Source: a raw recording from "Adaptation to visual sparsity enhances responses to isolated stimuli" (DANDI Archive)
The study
The authors image genetically targeted neurons of the motion-vision pathways in the optic lobe of living, head-fixed flies by two-photon microscopy while the fly views light and dark patterns. They ask whether responses depend on contrast changes being rare and isolated or dense.

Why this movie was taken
It is one recording of many, collected to compare ON- and OFF-pathway cell types; it was not chosen for what it shows and may be uneventful. Tm2 neurons (OFF-pathway medulla cells) express GCaMP6f (brighter = more calcium) in a female 2-7 days old (w+; R28D05AD, UAS-GC6f; R82F12DBD). Top: fluorescence. Bottom: change from the clip's median (grey none, white brighter, black dimmer). One plane; one minute starting 9.6 min into a 15 min recording; 195 frames, each averaging 4 raw frames at a stated 13 frames/s (the file also gives 3). Stimuli and their times are not recorded; scale and orientation unknown. Background was subtracted and the image smoothed. Large alignment jumps were undone in 314 raw frames; remaining whole-image jumps are not neural activity, and paired black and white edges may be tissue motion. Bleaching is uncorrected.

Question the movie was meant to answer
Does Tm2 calcium fluorescence change during visual stimulation, and if so where and when?

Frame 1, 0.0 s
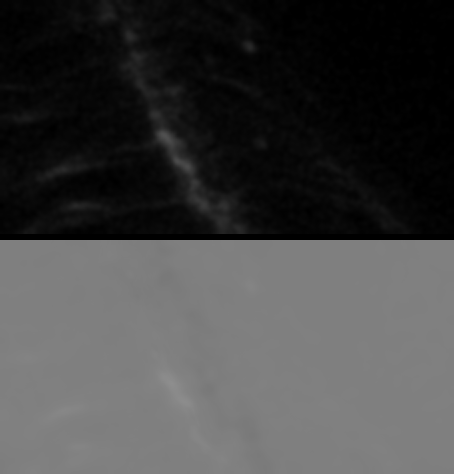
Tm2 neurons, columnar cells of the fly's OFF motion pathway, carry signals about local darkening, and here they show low GCaMP6f fluorescence with no clear response under way. From other work, each Tm2 has its cell body in the medulla cortex, branches through several medulla layers, where L2 is its main input, and sends an axon to the lobula, where it excites T5, the first direction-selective OFF cell. Tm2 typically depolarises transiently when its small patch of visual space darkens, and the resulting calcium entry brightens GCaMP6f. Because neighbouring columns view neighbouring points, a small or moving stimulus should light restricted or successive parts of the array, and a wide flash many columns together.

The oblique beaded band is probably a layer of Tm2 arbors or terminals, joined on one side by thin neurites that are likely axons; without orientation, I cannot say whether it is medulla or lobula. One stretch of the band is the brightest, and slightly above its median. That could be raised calcium in a few columns, but a dimmer strip runs parallel along its other flank, so a small tissue shift explains it at least as well. Resting calcium or indicator level may also differ among columns.

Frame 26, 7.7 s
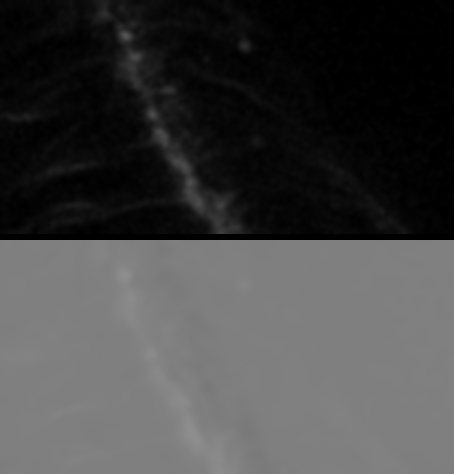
Tm2 neurons are probably active in this interval: calcium changes differently in different columns while the tissue stays almost still. From about 3 to 6 s, arbors toward the upper end of the layer brighten to roughly twice their earlier level. The central stretch, brightest at 0 s, does not follow them. Near 5.8 s the two parts even part company: the upper beads reach their peak while the lower half of the layer dips by about a third and recovers within 0.3 s. Neighbouring stretches rise and fall together, whereas the two ends of the layer vary independently. Neighbouring columns view neighbouring points, so small or moving dark features could drive such restricted changes. Without stimulus times I cannot say that vision caused them.

Tissue movement is a weaker explanation. The layer shifts only slightly and keeps its beads, and an isolated spot beside it holds nearly the same brightness, so neither drift nor unsteady light easily raises one end while lowering the other. A slight tilt could still contribute to the quickest dips. The faint dim strip along the flank appears because the layer's median position in this clip differs, not because those columns are silenced.

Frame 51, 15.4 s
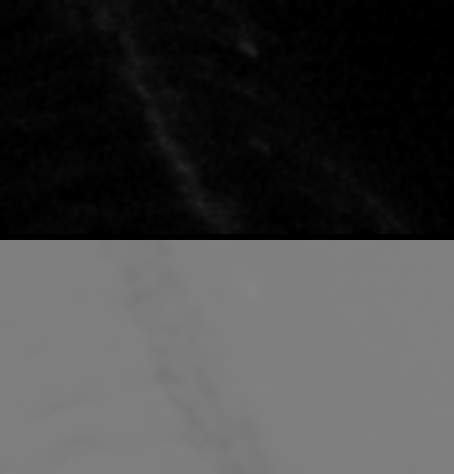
Tm2 neurons lose fluorescence together across many columns soon after 7.7 s, most simply because calcium falls throughout the array. The beaded layer and the neurites joining it drop to about 40% of their level within 0.9 s, with a half-time near 0.3 s, then stay low with only small fluctuations. The same beads and side branch remain recognisable in the same places, and the isolated spots beyond the layer stay as bright as before, which argues against a displacement, a focus change or a loss of excitation light. A fall this fast also suits GCaMP6f decay.

Probably an OFF drive that had kept many columns raised and fluctuating came to an end, or brightening reduced Tm2 depolarisation and calcium entry; without stimulus times I cannot choose. The low level is also steadier: the local rises and dips of the first seconds are gone, as expected if the columns are no longer being driven.

At 15.4 s the layer looks smoother and the isolated spots are stretched in the same direction, so tissue motion, not a new response, likely explains this last change.

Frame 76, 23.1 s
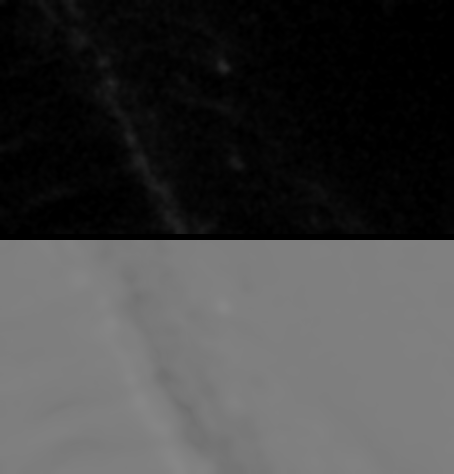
The Tm2 array stays in its low-fluorescence state, with no convincing response to darkening. After the smeared moment at 15.4 s, the beads of the layer separate again by 16.6 s. They brighten no more than neighbouring frames fluctuate, so this is recovery from motion rather than calcium entry.

The image jumps at 20.6 s, returns at 21.8 s and is displaced again at 22.2 s, where it stays to 23.1 s. The layer and both isolated spots move together, which accounts for the paired pale and dark strips along the layer: no group of columns is being excited beside a silenced one. All three jumps have nearly the same size along the same line, so they are more likely steps left in the alignment than the fly's own movements. A slower drift beneath them, visible in the spots from about 17 s, is probably real tissue movement.

Fluorescence has not recovered since 8.9 s, which suggests weak OFF drive. The isolated spots keep the same brightness as before the fall; one now stands above its median only because it has moved to a place that is usually dark. Structures that do not follow the layer's fall probably carry little calcium-dependent signal, which strengthens the reading that calcium, not focus, fell in the Tm2 arbors.

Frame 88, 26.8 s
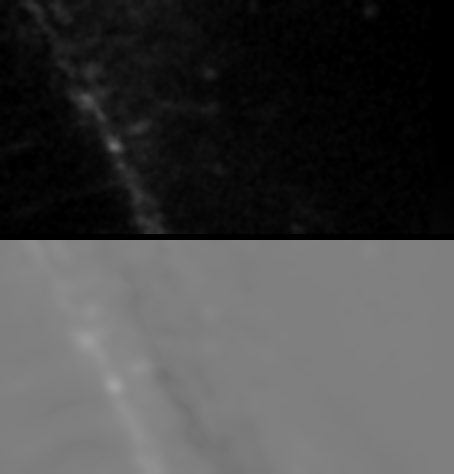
Tm2 neurons in many columns brighten together between 26.2 and 26.8 s, the strongest shared rise so far and a candidate visual response. The beaded layer roughly doubles within about 0.6 s along most of its visible length, most strongly at two beads, and a short side branch and fainter arbors beside it become visible. The central columns pass this doubling slightly before either end, by perhaps 0.3 s. The layer stays almost in place during this step, and the nearest isolated spot does not brighten, so neither a sideways shift nor stronger excitation light explains it well. Probably OFF input depolarised these cells and calcium entered through voltage-gated channels, with the uneven beads reflecting differences in local drive or indicator. A sudden focus change remains possible, and one bright frame cannot show how long the rise lasts.

The rise did not start from nothing: after a slow drift of the tissue, the layer had been climbing gently since about 25 s. That slow start is unlike the abrupt response to a single dark flash, and suggests drive that builds up. The persistent dark strip mostly marks the layer's former position.

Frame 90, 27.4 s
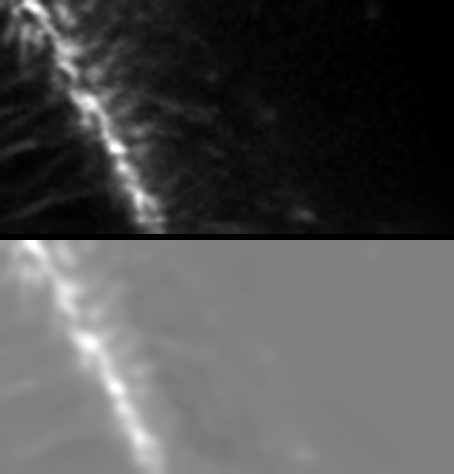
Tm2 neurons across the visible array now brighten strongly together, turning the rise at 26.8 s into by far the largest calcium response so far. The layer rises about two and a half times by 27.1 s and more than doubles again by 27.4 s, with all columns changing nearly together. Calcium entry probably reached several compartments of each cell, as widespread darkening would cause. The beaded layer and the fine arbors along one flank brighten first. The thin, probably axonal neurites on its other flank lag at 27.1 s and then climb proportionally faster, roughly tripling by 27.4 s. Calcium may therefore rise first in the arbors and slightly later in the neurites, though their weak signal makes the order uncertain. GCaMP6f can rise within a few hundred milliseconds, so the continued climb suggests ongoing or growing drive rather than one brief input.

The main beads hold their positions, and the nearest isolated spot stays about as bright through the rise, so neither sideways motion nor stronger excitation light accounts for it. The point brightening beyond the layer's lower end lies where curved fibres run, so it probably joins the same Tm2 response. A small focus shift could still reveal some of the fine processes.

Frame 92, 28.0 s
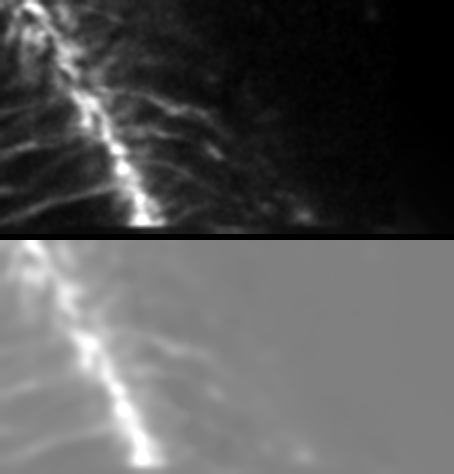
Tm2 neurons still show high fluorescence 1.2 s or more after the rise began, and calcium probably keeps climbing in part of the array. By 27.7 s the half of the layer nearest its lower end has brightened by nearly another half, with one mid-layer bead now rivalling its neighbour, while the upper end gains less than a tenth. The whole layer is now about seventeen times brighter than just before the rise. The lower columns may be reaching their peak last, as an edge crossing the visual field might cause, though drive that differs among columns would look similar.

Long, thin processes, one with swellings, appear on the flank that held only fine arbors, and are sharper at 28.0 s; those on the opposite flank become continuous with the layer. Calcium entering dim neurites could reveal them, and one follows nearly the course of a faint process that could already be traced before the rise. Others have no such forerunner, so a focus shift probably contributes. A blank strip at the lower edge shows that alignment is also changing. Yet the beads have moved very little, and a shift that small would not easily brighten every column so much. Sustained OFF drive plus some motion remains my best guess.

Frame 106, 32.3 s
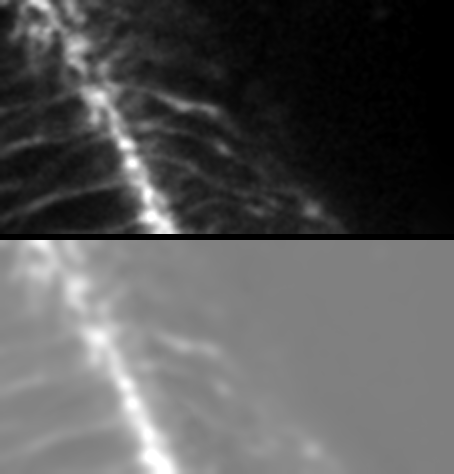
Tm2 neurons hold a high fluorescence plateau for another four seconds, with only slight dimming, about 14% in the upper and middle parts of the layer and less in the lower part. Isolated darkening usually gives Tm2 a brief response, and GCaMP6f would report its end within about a second, so a calcium explanation needs sustained or rapidly repeated OFF drive, or a lasting depolarisation that vision did not cause. No clear peaks and troughs appear, which fits drive too fast to resolve, a steady depolarisation, or an indicator close to saturation. A lasting focus change could also give a steady level. However, the layer's beads were traceable in nearly the same places before the rise, so the plane had not been missing them. I therefore favour sustained calcium, with focus altering mainly the fine processes.

This plane also shows the anatomy better: thin processes leave both flanks of the layer, and some on one side curve toward the distant spots. Cells passing through fit a medulla layer better than lobular terminals, and the curved processes may be axons gathering toward the chiasm.

At 32.3 s beads and neurites shift together, so this last change is tissue movement.

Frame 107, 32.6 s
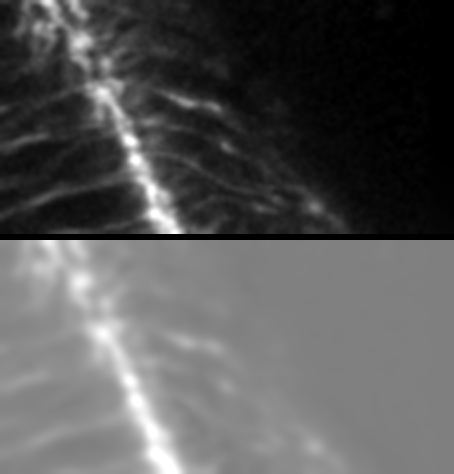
Tm2 neurons show no new calcium response here; their fluorescence stays high while the tissue moves. The beads of the layer, the neurites on both flanks and the distant spot all shift together by a similar small amount, and the beads keep nearly the same relative brightness. Columns responding to darkening would brighten in place, so this is movement, probably from the fly's muscles or the brain pulsating, and it continues the displacement that began at 32.3 s.

The neurites look crisper now, most likely because the tissue moved less during this averaged frame. One thin process can be followed from the mid-layer beads almost to the distant spot, which supports the convergence I suggested. It does not show that these are axons bound for the chiasm: fibres running to Tm2 cell bodies could also leave a medulla layer this way. The high signal, now more than five seconds old, outlasts a brief OFF response and persists while the tissue moves, so sustained calcium remains the better explanation.

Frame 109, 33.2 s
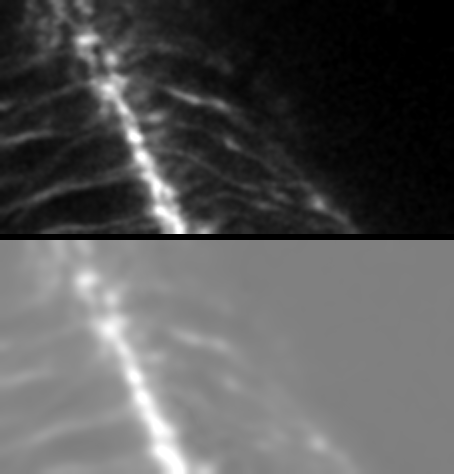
Tm2 neurons keep their plateau at 32.9 and 33.2 s, with no new OFF response; what changes is where the tissue lies. The layer, neurites and distant spot keep sliding together in small steps, and the beads along the middle and lower layer hold their brightness and order.

The arbors at the upper end seem to dim sharply at 32.9 s and less at 33.2 s, but this is not calcium falling in those columns. The loss ends at a straight edge that cuts through a bead and crosses arbors, neurites and background alike, so it is a border left mostly blank as the image was realigned. No conclusion about drive to that part of the visual field can be drawn from it.

A small patch beside the mid-layer sharpens while a neighbouring curved process weakens. Opposite changes beside steady beads suggest that the plane also shifts a little in depth, so the movement is probably not purely sideways. Because the layer's brightness hardly changes as the tissue moves, its high level does not depend on one exact position, which favours sustained calcium over a chance focus.

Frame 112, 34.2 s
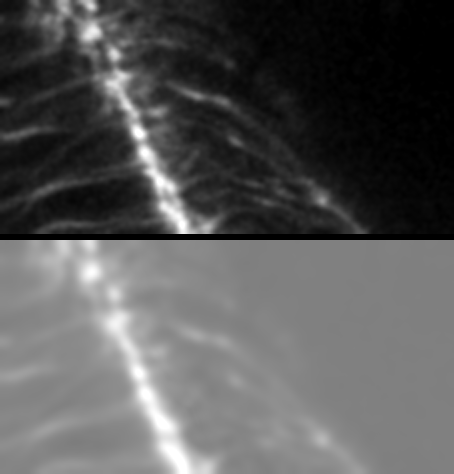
Tm2 neurons show no distinct new visual response here; the layer stays bright while the tissue keeps drifting and the plane probably cuts slightly different parts of the cells. The beads, neurites and distant spot move together in small steps, and the mid-layer beads stay recognisable at nearly the same fluorescence. Meanwhile, the curved process leaving the mid-layer fades, and a short oblique twig becomes visible near it by 33.8 s and sharper by 34.2 s. One thin branch disappearing as another emerges beside steady beads fits movement in depth better than calcium changing in single processes.

Arbors at the upper end are fully visible again from 33.5 s, because the blank border there is gone, not because OFF drive returned to those columns. The plateau has now lasted about seven seconds without a clear decay, far longer than one brief response. Its steadiness through continued drift favours sustained calcium entry, whether from continuous or rapidly repeated drive.

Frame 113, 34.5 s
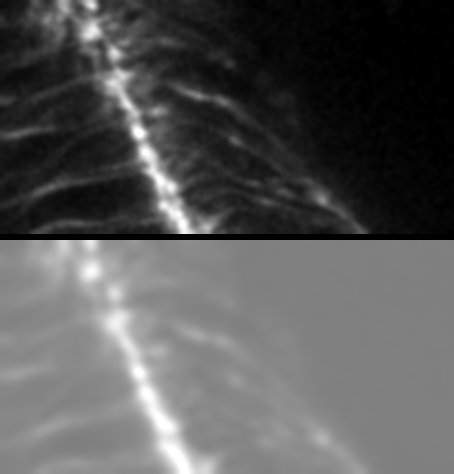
Tm2 neurons show no new calcium response in this 0.3 s; fluorescence stays high along the layer, and the beads keep their places and nearly the same relative brightness. The fine processes change instead: the oblique twig beside the mid-layer, sharp at 34.2 s, blurs into the surrounding faint arbors, while thin fibres arching from the lower layer toward the distant spot become a little easier to follow, and that spot dims slightly. Calcium could in principle differ between such branches, but opposite small changes beside steady beads more likely mean the plane is still shifting slightly in depth through the tissue. The twig's quick loss of definition makes it a poor sign of lasting change in any one cell.

The arbors at the upper end stay as bright as the rest of the plateau. A steady layer beside changing twigs suggests that calcium is high throughout the array, while focus decides which fine branches can be seen.

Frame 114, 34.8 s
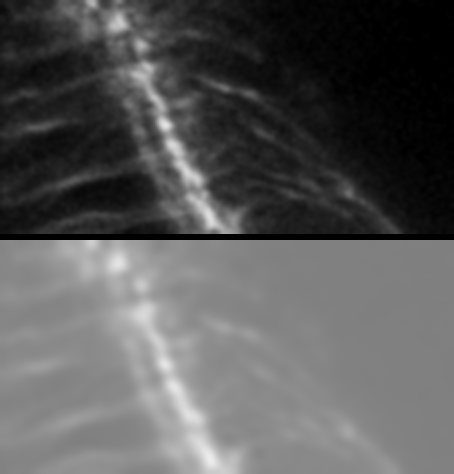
Tm2 neurons show no convincing calcium change here; the tissue, or its alignment, has jumped abruptly sideways. The beaded layer, the fine processes on both flanks and the distant spot all move together by much more than in earlier steps, and the mid-layer beads keep their order and spacing.

The layer looks dimmer, which could mean calcium falling across many columns as OFF drive ends. However, a faint second band now runs parallel to it, almost exactly where the layer lay at 34.5 s. The jump probably fell within this averaged frame, so the same arbors contribute signal at both the old and new positions. That would dim the layer without any fall in calcium. A second stratum of Tm2 arbors entering the plane is possible, since these cells branch in several medulla layers, but the match to the old position makes it less likely.

The fluorescence of the whole field has not fallen; it is about 3% higher than at 34.5 s. The light has been divided between two positions, so the plateau itself has not ended. The jump matches those of 20.6 to 22.2 s in size and direction, which favours an alignment step over a movement of the fly.

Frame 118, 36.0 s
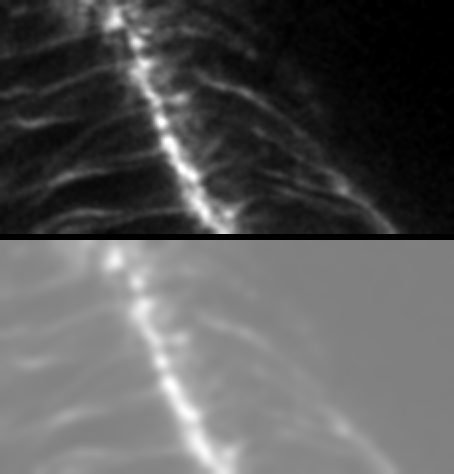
Tm2 neurons still carry the high fluorescence plateau, so the dimming at 34.8 s was not calcium falling as OFF drive ended. By 35.1 s the faint parallel band is gone and the beaded layer is bright again in its shifted position. A real second stratum of arbors would not be expected to vanish just as the layer recovers, which supports my reading that the jump fell within that averaged frame.

From 35.1 to 36.0 s the beads keep their order and nearly the same relative brightness, with no further rise or decay to suggest a new response. The layer and neurites drift slightly together, while a short side branch and faint oblique twigs beside the mid-layer become crisper, probably through small changes in motion or depth. One curved fibre can now be followed almost continuously to the distant spot and beyond, strengthening the idea of a converging bundle.

The tissue has now returned close to where it lay in the first fifteen seconds, and the beads, side branch and curved fibres match their early pattern well. Yet the layer is about fifteen times brighter than in the quiet period after 8.9 s. Nearly the same section at such different brightness makes a focus change an unlikely main cause. The nine-second plateau is best read as sustained high calcium.

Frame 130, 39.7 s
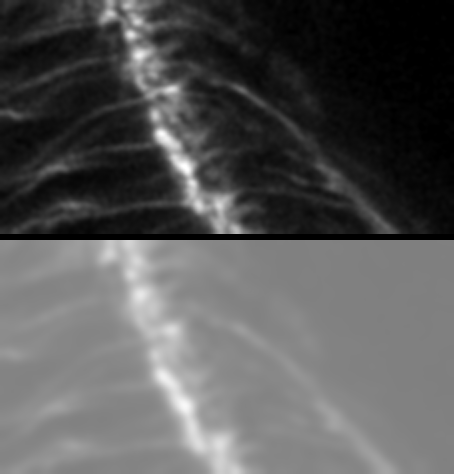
Tm2 neurons show no new calcium response over these 3.7 s; the layer dims slowly, and the plane appears to slide a little in depth through the arbors. Beads just below the short side branch dim gradually and the middle and lower layer lose about 15%, while a neurite meeting the layer at that branch grows from a faint trace at 36.0 s to a continuous fibre by 39.1 s. The fine arbors on the opposite flank also become more distinct. Calcium falling as drive waned could dim the beads, but would not easily strengthen a neurite beside them, so both slow decline and depth probably contribute.

The new fibre lines up with the side branch, as if one process crosses the layer. Overlap of two cells could look the same, but the alignment modestly supports a medulla layer with Tm2 neurites passing through.

The layer now lies exactly where it lay in the first fifteen seconds, with closely matching beads and neurites, yet it is more than ten times brighter than in the quiet period then. The plateau, now about 13 s long, therefore reflects sustained calcium far more than changed focus. Whether continuous visual drive or another lasting depolarisation maintains it remains open.

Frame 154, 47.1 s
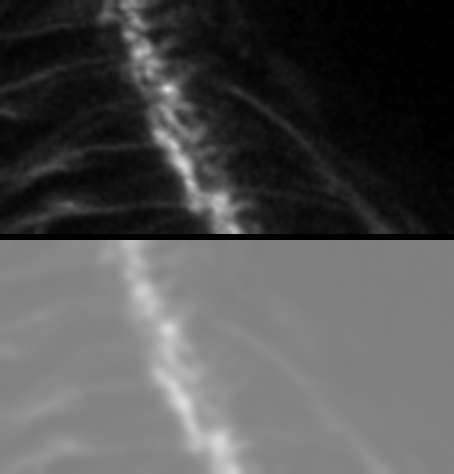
Tm2 neurons slowly lose fluorescence over these seven seconds, with no discrete visual response. The layer dims by about a fifth from 39.7 to 47.1 s, in its upper and lower parts alike, and the decline quickens after about 43 s. The long curved fibre and the small twigs joining it lose about half, while neurites on the other flank at first strengthen slightly and oblique arbors beside the mid-layer separate into finer strands. These unequal changes show that the plane is still drifting in depth, leaving some processes and cutting others more cleanly.

The shared dimming, by contrast, is most simply calcium beginning to fall throughout the array. After a single brief response GCaMP6f should be back to rest within about a second or two, so such a slow start suggests waning drive, slow calcium clearance, or an indicator only gradually leaving saturation. Bleaching could add to it, but would not sharpen those arbors while beads beside them fade.

The neurite that met the side branch weakens again, leaving a compact bright bead there. The apparent crossing was therefore brief, and supports one process passing through the layer less than I suggested. The absence of peaks within the plateau still argues against separate, well-spaced OFF responses.

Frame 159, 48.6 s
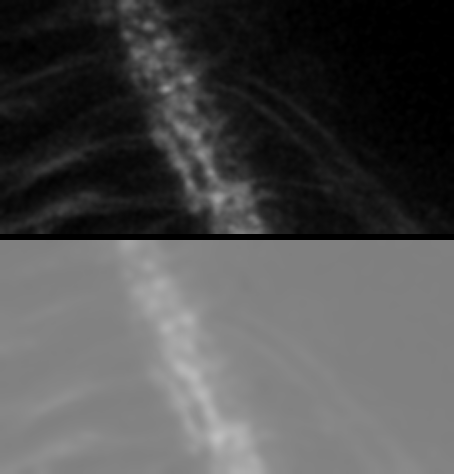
Tm2 neurons continue to lose calcium signal gradually, with no discrete response, while the image becomes doubled. The layer falls by about 7% from 47.1 to 48.0 s, and then the tissue or its alignment is abruptly displaced. From 48.3 s the brightest mid-layer bead, the lower strand of the layer and the curved fibre each gain a fainter partner, and by 48.6 s the partners nearly match the originals. All three pairs are offset by about the same distance in the same direction. Newly active neighbouring columns, or a second stratum of arbors entering the plane, would be unlikely to copy a bead and a distant fibre with one shared offset. As at 34.8 s, raw frames from two positions are probably averaged together.

This splitting would also halve the brightness of each arbor, so the sudden dimming of the layer need not mean that OFF drive ended at that moment. The fluorescence summed over the whole field avoids this problem, and it falls smoothly by about 15% from 47.1 to 48.6 s. The array's slow decline therefore continues beneath the doubling, without an abrupt step. The apparently wider, more granular layer is not evidence of extra Tm2 branches.

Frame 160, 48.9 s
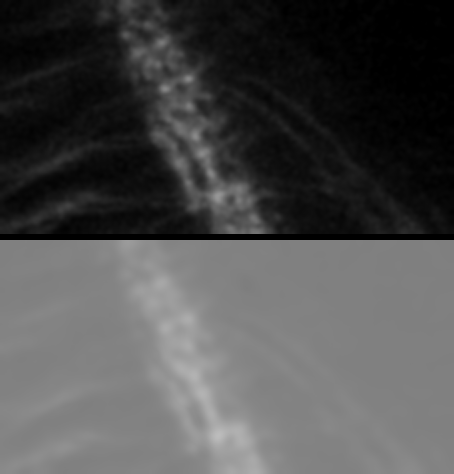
Tm2 neurons keep dimming slightly in this 0.3 s, by about 5% over the whole field, and no group of columns brightens or fades apart from the rest. This continues the slow shared decline rather than reporting a new response. The mid-layer bead, the lower strand and the curved fibre all remain paired, still with one shared offset and nearly equal partners, so the same arbors are probably still being recorded at two positions. Individual beads along the lower strand look more distinct, and matching beads can be picked out in its partner, which suggests steadier tissue at each position rather than calcium entering particular arbors.

The persistence does refine my comparison with 34.8 s: one jump within a single averaged frame cannot explain doubling that has lasted since 48.3 s, so the tissue or its alignment must be switching repeatedly between the two positions. Such switching by a constant offset is more likely an alignment fault than behaviour of the fly. A real second stratum of arbors would also persist, but would be unlikely to repeat the distant fibre at the same offset.

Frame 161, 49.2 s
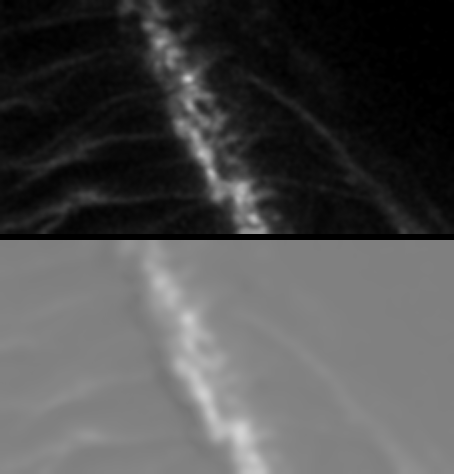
Tm2 neurons show no distinct new calcium response here; the tissue, or its alignment, has settled for this frame into one of its two alternating positions. The mid-layer bead, the lower strand and the curved fibre all lose their partners together, and each survivor lies where one member of its pair lay at 48.9 s. This strongly supports double recording of the same arbors rather than a second stratum or newly active columns. The layer brightens as it becomes single, as expected when each arbor's signal is no longer split. Fluorescence summed over the field still falls, by about 2%, so no calcium rise is hidden in this recovery. The slow decline of the array simply continues. The dark strip beside the layer marks a position it often occupied, not silenced cells.

A neurite again meets the lower layer, nearly opposite a faint fibre running to the curved bundle. That modestly revives the idea of Tm2 processes crossing a medulla layer, which I weakened at 47.1 s, though two overlapping cells could look alike.

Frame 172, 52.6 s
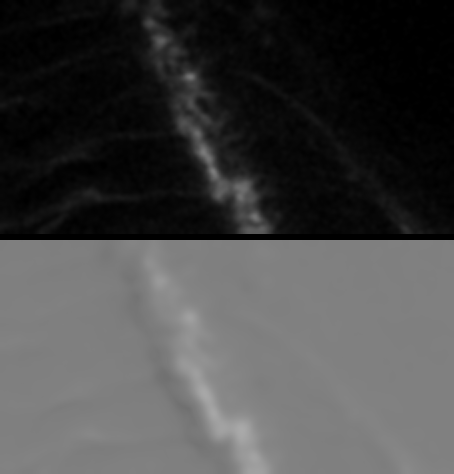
Tm2 neurons lose fluorescence together across the visible array, with no new OFF response. The layer, the neurites on one flank and the curved fibre on the other are all dimmer by 51.1 s than at 49.2 s, and by 52.6 s the layer has fallen to little more than half, and the neurites to about 40%. Beads and fine arbors hold nearly the same pattern and position, so the plane is still cutting the same parts of the cells and depth drift contributes little. A loss of excitation or collected light would also scale everything together, but a faint spot beyond the layer's upper end fades much less than the layer. Calcium falling in every compartment as a lasting depolarisation ends is therefore the best explanation.

The fade is slower than GCaMP6f needs after a brief response, and faster than the gentle decline before 47 s. Calcium is probably being cleared slowly after a long load, or the drive is still waning rather than stopping at once.

The partner strand returns at 49.8 and 50.5 s and is gone by 51.1 s, so the tissue had not settled at 49.2 s as I wrote. The layer keeps dimming while single, so doubling cannot explain the later loss.

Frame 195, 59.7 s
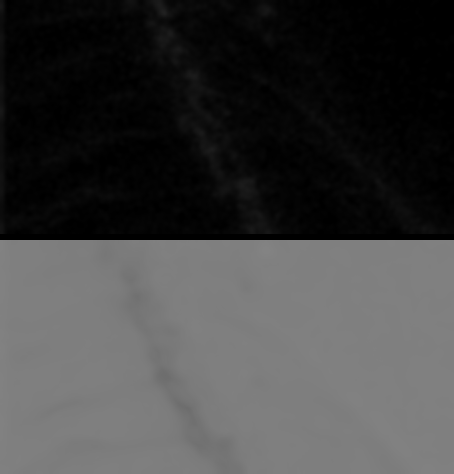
Tm2 neurons continue to lose fluorescence throughout the layer, with no new OFF response. The beads fade steadily from 53.8 s, and by 59.7 s the layer has fallen more than fourfold, back to about the quiet level seen between 8.9 and 25 s. Calcium is most simply returning to rest across all columns. The decline has lasted more than ten seconds, much longer than GCaMP6f needs to report the end of a response, so a long depolarisation is probably ending gradually, or a large calcium load is slowly being cleared.

The pattern of the cells does not change as they dim: the mid-layer bead, the lower notch, the flanking neurites and the curved fibre still match those of 49.2 s, so the plane has not left the layer. A spot beyond the layer's upper end holds its brightness and therefore stands out more, which argues against a loss of light. Such spots probably carry little calcium-dependent signal.

The layer doubles again from 55.1 to 55.7 s and is single by 56.0 s, and the image jumps briefly to its other position at 59.4 s, so alignment steps continue. The remaining dark strip marks the layer's former position, not inhibited Tm2 cells.

